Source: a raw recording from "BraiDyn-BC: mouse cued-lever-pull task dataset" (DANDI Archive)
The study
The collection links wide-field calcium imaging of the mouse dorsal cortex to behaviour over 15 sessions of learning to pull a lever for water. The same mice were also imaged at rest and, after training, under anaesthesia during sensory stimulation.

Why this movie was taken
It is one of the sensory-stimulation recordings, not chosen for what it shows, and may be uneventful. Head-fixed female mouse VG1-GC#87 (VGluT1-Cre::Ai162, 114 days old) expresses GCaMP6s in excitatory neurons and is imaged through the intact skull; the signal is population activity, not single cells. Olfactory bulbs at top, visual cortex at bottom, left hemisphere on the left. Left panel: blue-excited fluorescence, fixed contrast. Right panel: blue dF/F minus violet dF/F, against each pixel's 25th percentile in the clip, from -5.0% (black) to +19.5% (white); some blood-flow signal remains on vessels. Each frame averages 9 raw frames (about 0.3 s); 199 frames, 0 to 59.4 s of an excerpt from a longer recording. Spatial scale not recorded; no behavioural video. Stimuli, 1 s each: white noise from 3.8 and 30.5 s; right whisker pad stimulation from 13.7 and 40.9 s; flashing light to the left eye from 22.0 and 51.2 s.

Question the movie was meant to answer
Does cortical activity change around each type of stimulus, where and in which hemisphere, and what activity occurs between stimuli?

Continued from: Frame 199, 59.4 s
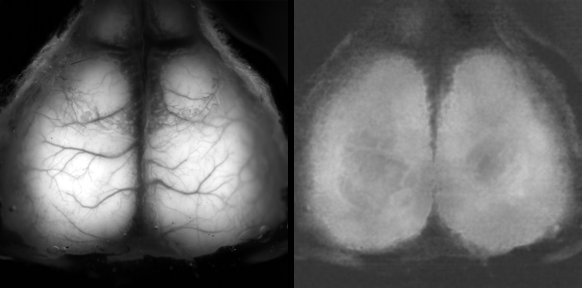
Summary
Recurrently connected excitatory neurons, probably coupled across hemispheres by callosal and thalamic pathways, carry cortex through repeated active and silent states, as is typical under anaesthesia; GCaMP6s reports the pooled calcium. Near-global waves arose without any stimulus, for example at 7.5, 9.6, 12.6, 25.5 and 57.0 s. Starting sites varied, but many waves began anterolaterally, activity often passed between anterolateral and medial-posterior cortex, and anterolateral cortex frequently fell silent first (6.3, 15.9, 38.4 s). In other anaesthetised mice most spontaneous slow waves also travel from front to back [PMC9722264], and in rats under isoflurane bursts start at shifting foci and largely mirror each other across hemispheres [PMC7835516]. Near-silence followed at 11.4, 30.3 and 43.8 s and was deepest at 48.6 s.

Sensory input added local responses to this cycle. Right whisker stimulation was followed by peak activity in left lateral cortex at 14.4 to 15.9 s and 41.4 to 42.6 s. Left-eye flashes most strongly activated right visual cortex, from 22.5 s with the excess largest at 24.6 s, and from 51.6 s with a peak at 53.4 s. Both noises coincided with broad waves (from 3.9 and 30.9 s). The olfactory bulbs had a long active episode from about 31 s, dimming by 47.7 s. The clip ends in an unprompted wave.

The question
The movie answers partly. Visual responses are convincing: both flashes gave by far the largest right-over-left differences of the clip, and at 51.6 s right visual cortex lit up while left visual cortex was at reference and most of cortex quiet. Whisker responses are probable: both favoured left barrel and neighbouring somatosensory cortex, and the second gave the largest left-over-right excess in the clip (about 7% dF/F at 42.3 s), but the first excess (about 4%) was no larger than unprompted left biases at 29.1 and 33.6 s. Two trials per stimulus on top of spontaneous waves cannot give reliable latencies or amplitudes.

Noise remains unresolved: both trials were followed by waves out of silence, but the first already showed a slight frontal lift at 3.6 s and no auditory focus, and the posterolateral foci at 30.9 s are only suggestive. Between stimuli, largely bilateral waves recur roughly every 2 to 5 s, so wave timing alone cannot show triggering.

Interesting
1. The bulbs stayed bright through cortical silences, and the left was usually stronger (31.2 to 42.6 s). Their fluorescence before blood-flow correction rose too, where added blood would darken them, so a calcium rise is likely. It could reflect airflow-driven input or a change in anaesthetic depth. I am fairly confident of the dissociation from cortex, less of its cause. Recording respiration, blocking one nostril and imaging GFP controls would test it.

2. Right visual cortex kept strengthening relative to the left after the first flash ended, and kept brightening after the second, suggesting late thalamocortical or recurrent firing. Confidence is moderate, because waves overlap, especially at 53.4 s. Electrophysiology across many flashes, sorted by cortical state, could separate this from slow calcium kinetics.

3. Paired central somatosensory patches lagged in many waves, the right one already weak at 0.0 s and again at 28.5 and 59.4 s. The left whisker area was weaker after being driven, then recovered. Right visual cortex was also weaker after the flash, but right lateral cortex shared that deficit at 57.0 s, so adaptation to the flash is not a full explanation. Weak recurrent drive and adaptation could contribute; confidence is low to moderate. Area mapping, better blood-flow correction and stimulus-free controls would help.

